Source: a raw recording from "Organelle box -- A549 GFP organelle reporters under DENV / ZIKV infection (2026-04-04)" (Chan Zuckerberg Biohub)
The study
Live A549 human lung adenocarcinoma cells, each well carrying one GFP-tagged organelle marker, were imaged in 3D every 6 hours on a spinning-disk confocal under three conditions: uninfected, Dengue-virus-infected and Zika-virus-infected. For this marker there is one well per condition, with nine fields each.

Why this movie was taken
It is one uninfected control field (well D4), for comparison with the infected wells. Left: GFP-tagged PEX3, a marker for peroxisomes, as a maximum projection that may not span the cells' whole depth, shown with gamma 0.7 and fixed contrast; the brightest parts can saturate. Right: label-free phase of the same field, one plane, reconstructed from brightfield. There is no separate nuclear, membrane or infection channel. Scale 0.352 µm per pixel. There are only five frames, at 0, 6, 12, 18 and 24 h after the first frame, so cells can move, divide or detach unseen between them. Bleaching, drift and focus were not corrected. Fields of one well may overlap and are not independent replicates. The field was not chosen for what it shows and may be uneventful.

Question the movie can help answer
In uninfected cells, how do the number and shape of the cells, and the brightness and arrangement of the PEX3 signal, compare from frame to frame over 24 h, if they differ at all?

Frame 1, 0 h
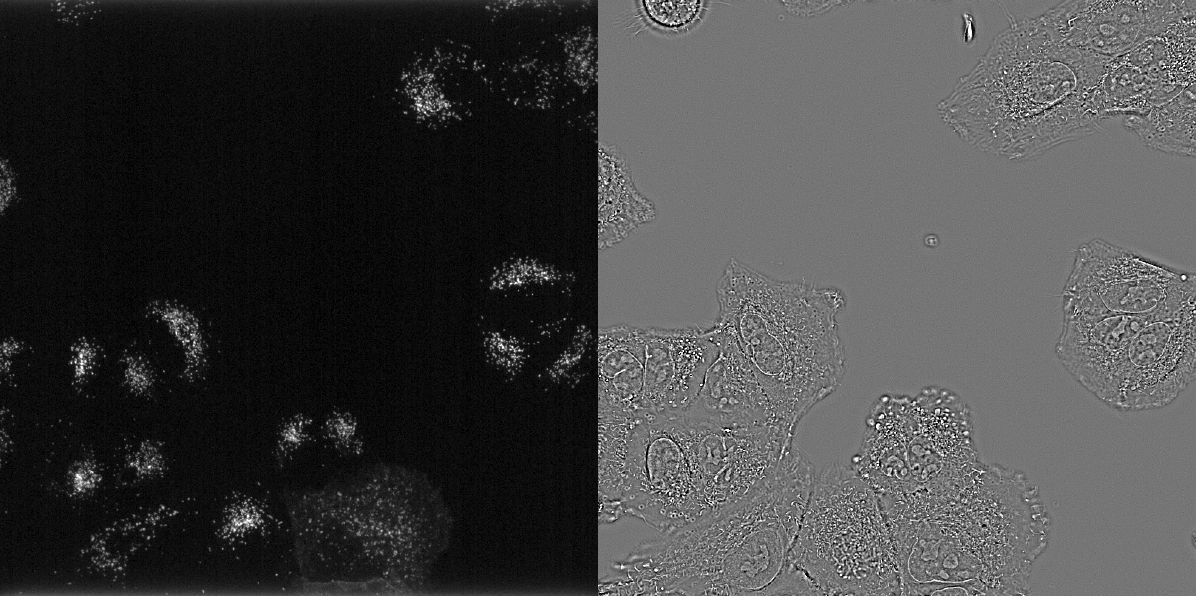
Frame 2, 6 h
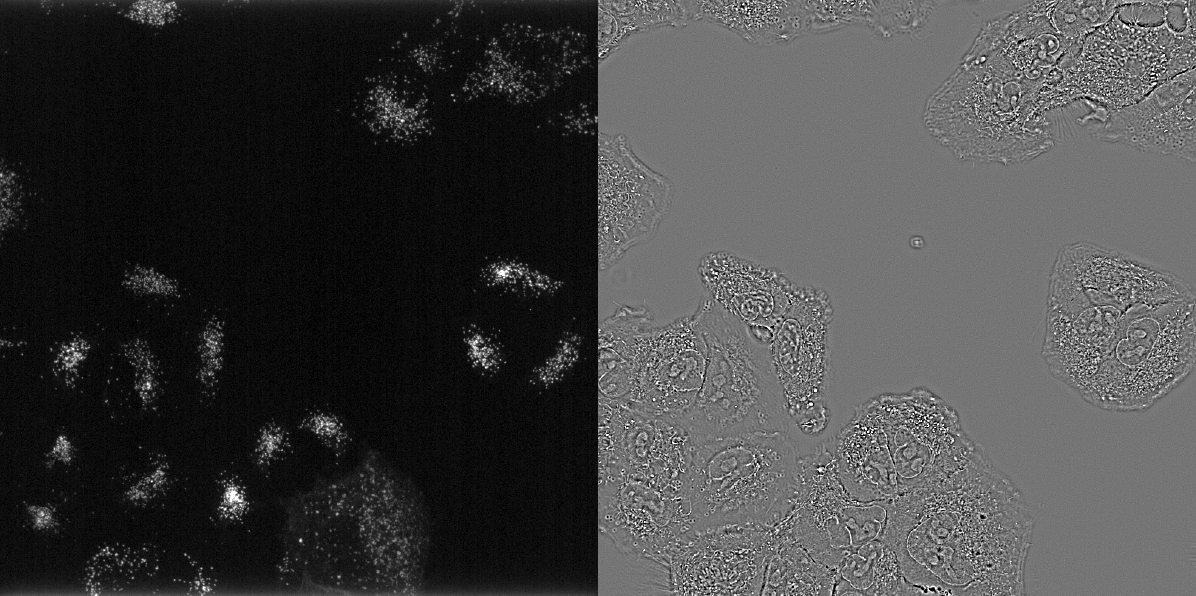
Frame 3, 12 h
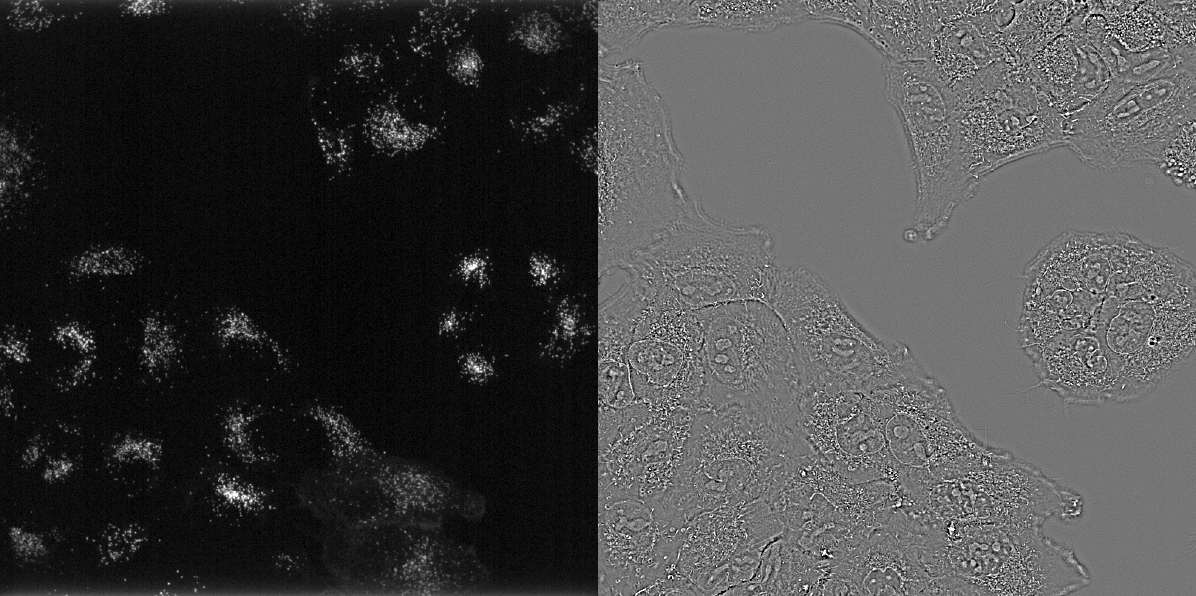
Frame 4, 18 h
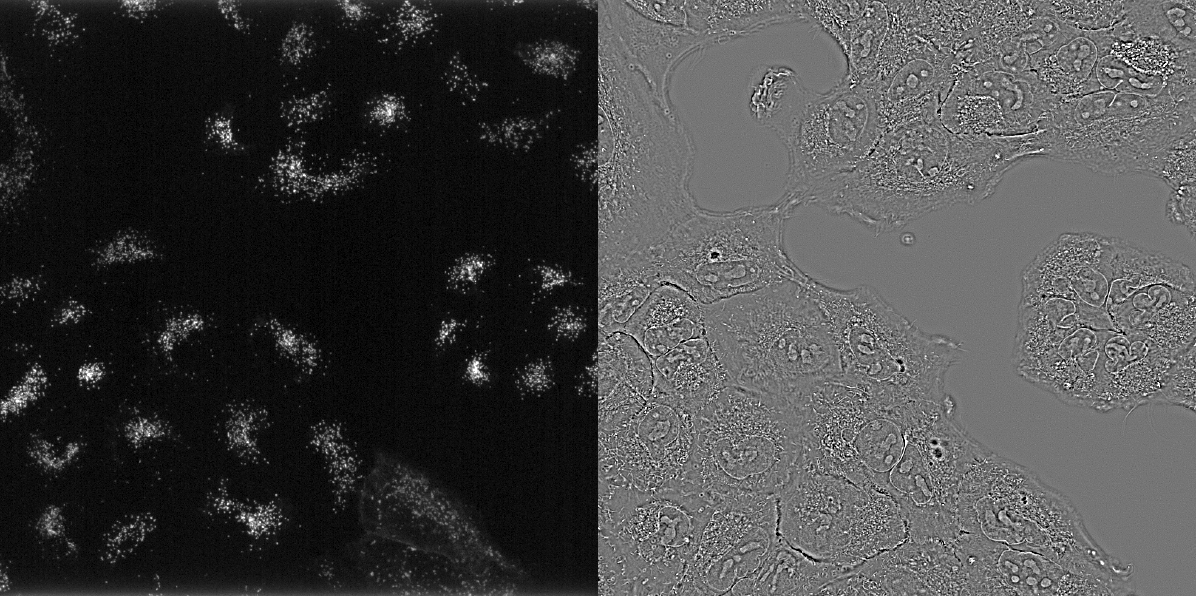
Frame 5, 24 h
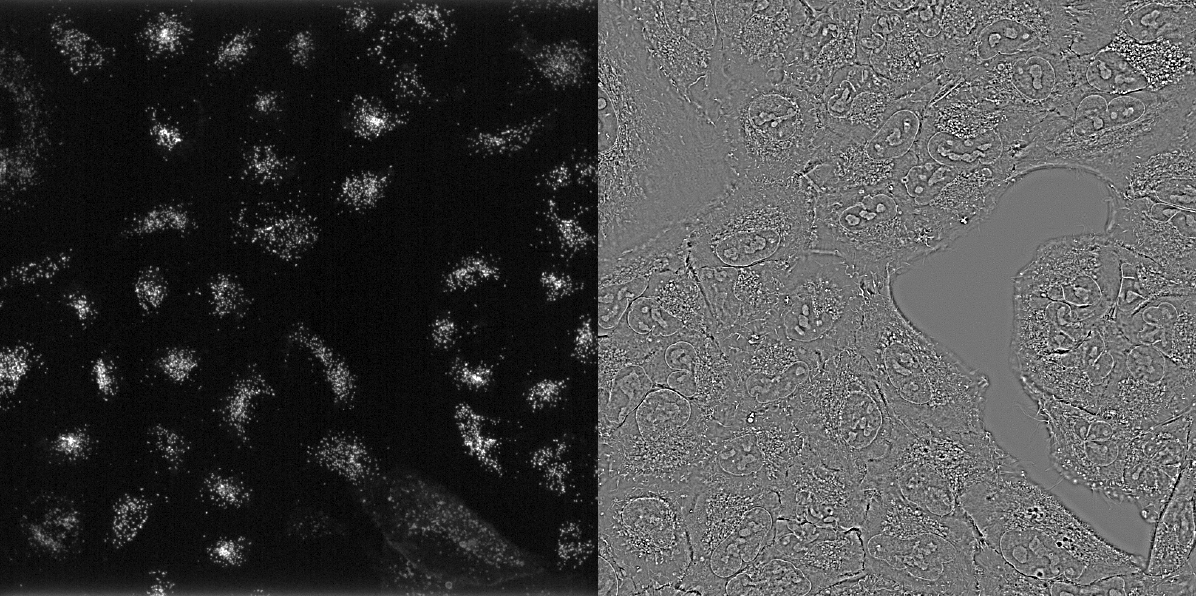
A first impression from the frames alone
Persistent hazy PEX3 state confined to individual cells, with a change in puncta layout. A cell-wide diffuse signal stops sharply at the cell outline next to non-hazy neighbours and is present in all five frames. At 0 h the hazy cell also has sparse, scattered puncta and no tight juxtanuclear cluster. By 12-24 h its successors still carry haze but have more gathered puncta. Haze and loss of clustering therefore start together and later partly separate. Inference: a stable, perhaps heritable state, such as excess PEX3-GFP for the available PEX19 or peroxisomes, or mistargeting to ER or mitochondria. Autofluorescence cannot be excluded, and descent of the pair from the large cell was not seen.

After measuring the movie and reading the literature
Two hazy cells with broader, dimmer GFP dots
Two adjoining cells in an uninfected peroxisome-reporter field glow over their whole outline for 24 hours and hold broader, dimmer dots than other cells, so their GFP may sit on a different protein or be misplaced; the movie cannot say which.

Tests against first: the experiments that would name the labelled protein, a same-day LAMP1 movie, a LAMP1 or PEX14 co-stain, or tag genotyping, could not be run. A systematic rim test went against a surface-membrane reading, with roughly 1 of 33 border sectors enhanced.

What is seen. Most cells in this control field show sharp PEX3 dots gathered beside the nucleus on a dark background. One adjoining pair at the lower edge differs in all five frames. Its diffuse signal is 13-29 units, against 2-5 in neighbours and 0-1 in the gap, and it fills the phase outline. The bottom bright band is a fixed feature of all six movies and not the source. The pair is already present at 0 h, so later hazy cells need not descend from the large one.

The claimed change in layout is not supported. Dot density stays at 12-13 per 100 µm², and dots remain scattered, with slight concentration only at 12 h.

The stronger difference is in the dots. They are broader than elsewhere in the field in 15 of 15 frame-by-brightness comparisons. Sharp dots injected into the haze are recovered as sharp, and five non-hazy areas with scattered dots are sharp too. Isolated dots are also dimmer in 5 of 5 frames. A ring about 2 µm wide appears once. A maximum projection could merge dots at different depths or hide elongation, so 'broader' need not mean another organelle; one DENV tile without haze was broad as well (n=13). The projection could not create haze confined to two cells.

Interpretation, inferred. Two accounts remain. GFP may be on another protein, by carry-over from another line such as LAMP1 or off-target tagging (about 45%); LAMP1 passes through the cell surface on its way to lysosomes. Or PEX3-GFP may be in excess or misplaced (about 35%): overflow between targeting routes is proposed for exogenous PEX3-GFP, and a nuclear-edge high in 3 of 4 frames leaves ER open, but dimmer dots argue against simple excess. Autofluorescence is less likely: puncta-free cells elsewhere in the well are mostly dimmer and perinuclear.

Extent. One pair, one field; absent from five other movies opened. Stability over 24 h is seen for the hazy region; heritability is untested. The record is silent and no paper was found. The practical use is a caution: check line purity and tag identity before reading haze in infected wells as mistargeted PEX3.

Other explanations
1) Excess or mistargeted PEX3-GFP at ER, cytosol or mitochondria, with enlarged or elongated peroxisomes (first reader's family): about 35%. For: diffuse plus dots; more total signal (diffuse part of the 0 h cell ~300k vs median neighbour cluster ~137k, though the two areas were defined differently); nuclear-edge high in 3 of 4 frames and no general rim. Against: isolated dots are dimmer, not brighter; no reticulum seen by eye.
2) PEX3-GFP itself at plasma membrane/endolysosomes: about 7%. No support separable from the leading account; weakened by the rim test.
3) Autofluorescence or sick cell: about 8%. Puncta-free, possibly untagged cells in uninfected_7 read about 5-18 and perinuclear, nuclei ~0; the hazy cells move and keep normal nuclei. No empty channel exists, so not excluded.
4) Optical/projection artefact for the haze: about 2%; for the dot width alone, depth overlap or elongation is possible, about 15-20%, since a maximum projection was used.

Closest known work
Nearest opened: PMC4172262 (passages read), exogenous PEX3-GFP in mammalian cells, proposed to overflow between direct and ER routes at high expression, with no change in peroxisome number. Same: PEX3-GFP, expression-dependent routing. Differs: no account in the passages read of rare cells with stable cell-wide haze and broader dots. PMC13193097 (passages read): newly made LAMP1 passes through the plasma membrane to lysosomes; supports plausibility only. PMC5064655 (opened; only reference-list hits; abstract in a check: PEX3 inserts into ER). PMC7659723 (abstract only): yeast Pex3-Inp1 tethers peroxisomes to the plasma membrane. Left as new: only a description of one pair of atypical cells in this dataset.

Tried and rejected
My own first claim of a generally rim-enhanced haze: dropped after the sector test (about 1 of 33). 'No nuclear-envelope signal': dropped (local high in 3 of 4). Bottom band as cause of haze: rejected. Haze or noise widening the dots: rejected by injection. Scattered layout alone giving wide dots: rejected, 5 of 5 scattered non-hazy areas sharp. Low field position: dots there are sharp, 0.61 px. Lasting gathering of puncta: rejected. Nearest-neighbour distance: uninformative, 5 px everywhere. One DENV tile reached sigma 0.90 (n=13) without haze, so broad dots are not unique to hazy cells at small n.

